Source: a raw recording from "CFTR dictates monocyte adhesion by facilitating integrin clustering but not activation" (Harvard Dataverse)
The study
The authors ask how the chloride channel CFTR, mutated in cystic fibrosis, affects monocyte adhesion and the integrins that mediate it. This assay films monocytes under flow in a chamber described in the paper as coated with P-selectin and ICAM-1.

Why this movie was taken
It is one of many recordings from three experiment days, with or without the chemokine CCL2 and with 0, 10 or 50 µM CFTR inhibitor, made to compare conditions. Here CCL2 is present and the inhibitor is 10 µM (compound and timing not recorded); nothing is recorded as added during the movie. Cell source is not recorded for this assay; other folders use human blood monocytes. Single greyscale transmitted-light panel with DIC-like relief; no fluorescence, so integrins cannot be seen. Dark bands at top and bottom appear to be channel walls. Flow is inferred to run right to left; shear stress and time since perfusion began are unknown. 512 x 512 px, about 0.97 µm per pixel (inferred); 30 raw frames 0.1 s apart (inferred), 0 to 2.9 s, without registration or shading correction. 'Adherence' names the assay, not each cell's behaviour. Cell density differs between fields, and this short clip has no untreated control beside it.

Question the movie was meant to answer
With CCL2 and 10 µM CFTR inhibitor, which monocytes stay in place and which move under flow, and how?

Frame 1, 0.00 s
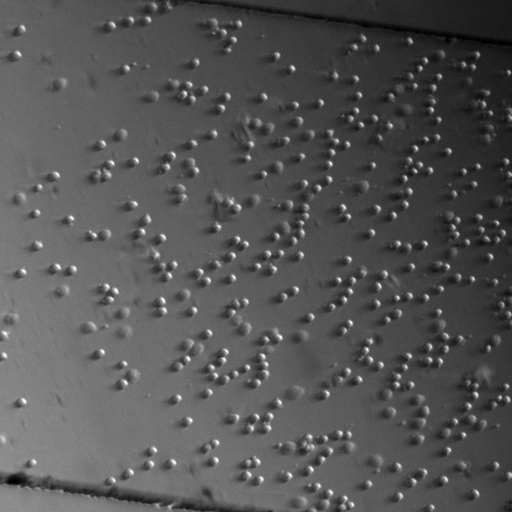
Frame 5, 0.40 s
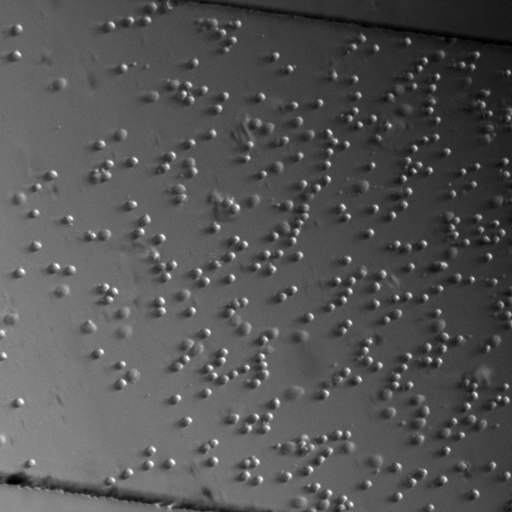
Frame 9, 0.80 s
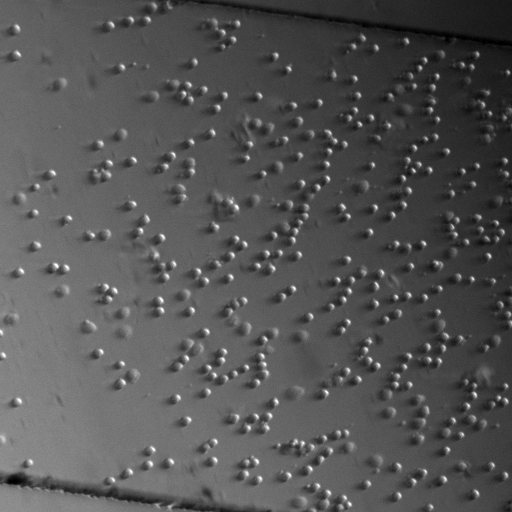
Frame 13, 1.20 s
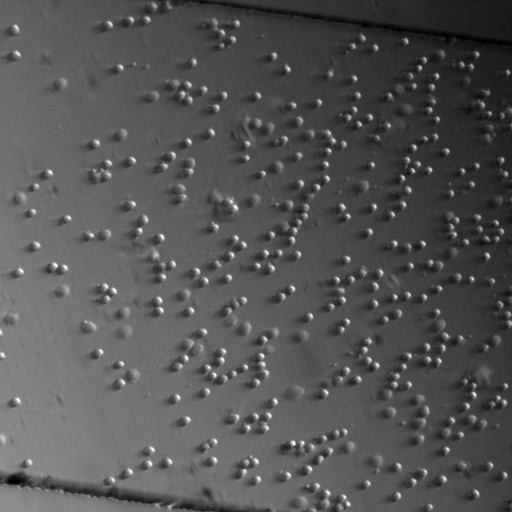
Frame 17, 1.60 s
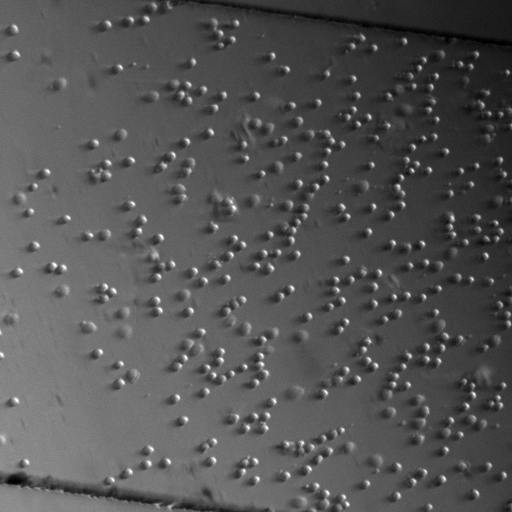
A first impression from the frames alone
Monocyte chains tilt mostly to one side of the flow axis. Frames: most chains and many touching doublets lean the same way, with the upstream member displaced toward the upper wall. Only a few (one segment downstream of mid-channel, one arm of the V-shaped group) lean the other way. Rollers themselves move almost parallel to the walls, so oblique flow does not obviously explain the tilt. Established: in a mirror-symmetric channel, secondary capture or pairwise hydrodynamic interaction may produce oblique pairs, but should give equal numbers of both tilts. Inference: a one-sided bias suggests an asymmetric cause, such as striped or graded P-selectin/ICAM-1 coating, secondary cross-flow, chamber tilt during settling, or an earlier flow direction. DIC shading runs along a similar diagonal and may exaggerate the impression.

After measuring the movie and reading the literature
Monocyte chains do not mostly lean one way
In this movie 129 of 242 oblique neighbouring pairs of white blood cells (53%) lean toward the claimed side of the flow and 113 lean the other way, which is within the range of random layouts, so a tilt shared by most chains is not there.

Monocytes held on an adhesive floor often sit in touching rows. If most rows leaned the same way relative to flow, something in the chamber would have to break left-right symmetry. The first reader saw such a lean. At that strength it is not there, though a weak excess cannot be dismissed. The decisive tests of cause, a rotated chamber and a labelled coating, cannot be run on these files.

I took the direction of motion from the cells: movers drift along an axis sloping about 9.6 degrees, near the wall lines. I then measured the signed angle of every neighbouring pair. With cells located by their bright spots, 143 of 268 oblique pairs lean the claimed way. With a detector that integrates the relief, 129 of 242 do. Changing the axis, omitting the long mid-channel chain or splitting the field gives 0.52 to 0.54. Groups of five or more cells split 2 to 0, 4 to 4 or 7 to 5, depending on the linking distance.

The image is a single DIC projection, and its shading hides some contact pairs. I therefore rendered random layouts from real cell patches. They read 0.49 on average, and 7 to 12 percent reach the observed share. Layouts with a true share of 0.63 read 0.60 to 0.61, so a lean shared by most pairs would have shown. The shading cannot create the remaining excess. The clip lasts three seconds and its frames repeat the same cells, so it is in effect one sample of one field.

What speaks against a plain null is the steep pairs: 109 of 192 lean the claimed way, which 3 percent of random layouts reach; the other detector gives 116 of 210 and 10 percent. I chose that cut after looking, and several were tried.

None of five other movies shows the claimed lean. With the bright-spot detector all five tip slightly the other way. In the untreated field 8 this is more than detection loss: 126 of 297 lean the claimed way, and none of 60 random layouts is that low; the second detector agrees. I have no explanation for it beyond local layout. Opposite signs argue against one channel-wide cause, unless the fields come from different channels.

Why the eye saw a lean is untested. One conspicuous chain and the diagonal shading of every cell, about 30 degrees, are my inference.

The dataset record does not mention orientation, and the paper could not be opened. The nearest paper I opened concerns capture downstream of an adherent neutrophil, not a one-sided tilt. Nothing new is left to claim.

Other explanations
1. Weak local asymmetry (uneven coating, density gradient, earlier flow). For: NA field 8 reads 126 of 297 + (0.42) and 114 of 262 (0.44), reached by 0% and 2% of 60 random layouts; main has the steep excess. Against: opposite signs, several fields and cuts tried, no coating label. About 10% as a real effect in main.
2. DIC detection bias. Recovery drops to 0.80 near 30 deg up-right and 0.78 near 135 deg at 9 px, yet whole-field nulls at 6-20 px stay at 0.48-0.49. So it moves the split by only 1-2 points toward minus and neither makes the main + excess nor explains NA field 8. It matters more for contact pairs (null 0.44-0.46 in four of five fields).
3. One channel-wide cause (chamber tilt, cross-flow) with a fixed sign. Main and NA field 8 have similar wall angles and opposite signs. About 2%; they may be separate channels, so this is not decisive.
The tests that would separate these, namely a rotated chamber and labelled P-selectin and ICAM-1, cannot be run on these files.

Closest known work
PMC3281875 (opened, passages) is nearest: moving tumour cells tend to be captured downstream of an adherent neutrophil, not upstream or lateral. Same: relative position of adherent neighbours under flow. Differs: tumour cell-neutrophil pairs, and no signed one-sided tilt in the passages read. Nothing is left as new, because the tilt was not confirmed.
PMC13685610 (opened, passages): cites the source study and extends it to the actin cortex; no arrangement analysis in the passages read.
PMC6527602 (search opening only): L-selectin background. Searches returned no signed-angle study of leukocyte chains; PMC coverage only.

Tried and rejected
A first integration had the wrong sign and picked halos; redone. Loose thresholds caught debris and wall; tightened. Axis 5 to 15 deg gives 0.52-0.54; upstream and downstream halves 0.53 and 0.54; without the long-chain box 0.53; image horizontal 137/118. A positive-control rerun crashed after main because a template variable was overwritten; the null was rerun for the five other fields, but the larger positive control exists for main only.
Measurements against a plain null elsewhere, all minus: stricter integrated threshold, frame 1, field 3->folder other2 is too sparse (4/4; 2/6 in frame 30), CCL2 10 uM field 8 26/44 (CI 0.27-0.48), NA 50 uM field 9 40/62 (CI 0.31-0.48). The last two are within the rendered null at the standard threshold; the strict threshold was not rendered. NA 50 uM field 9 weakens to 73/76 and 67/69 in later frames.

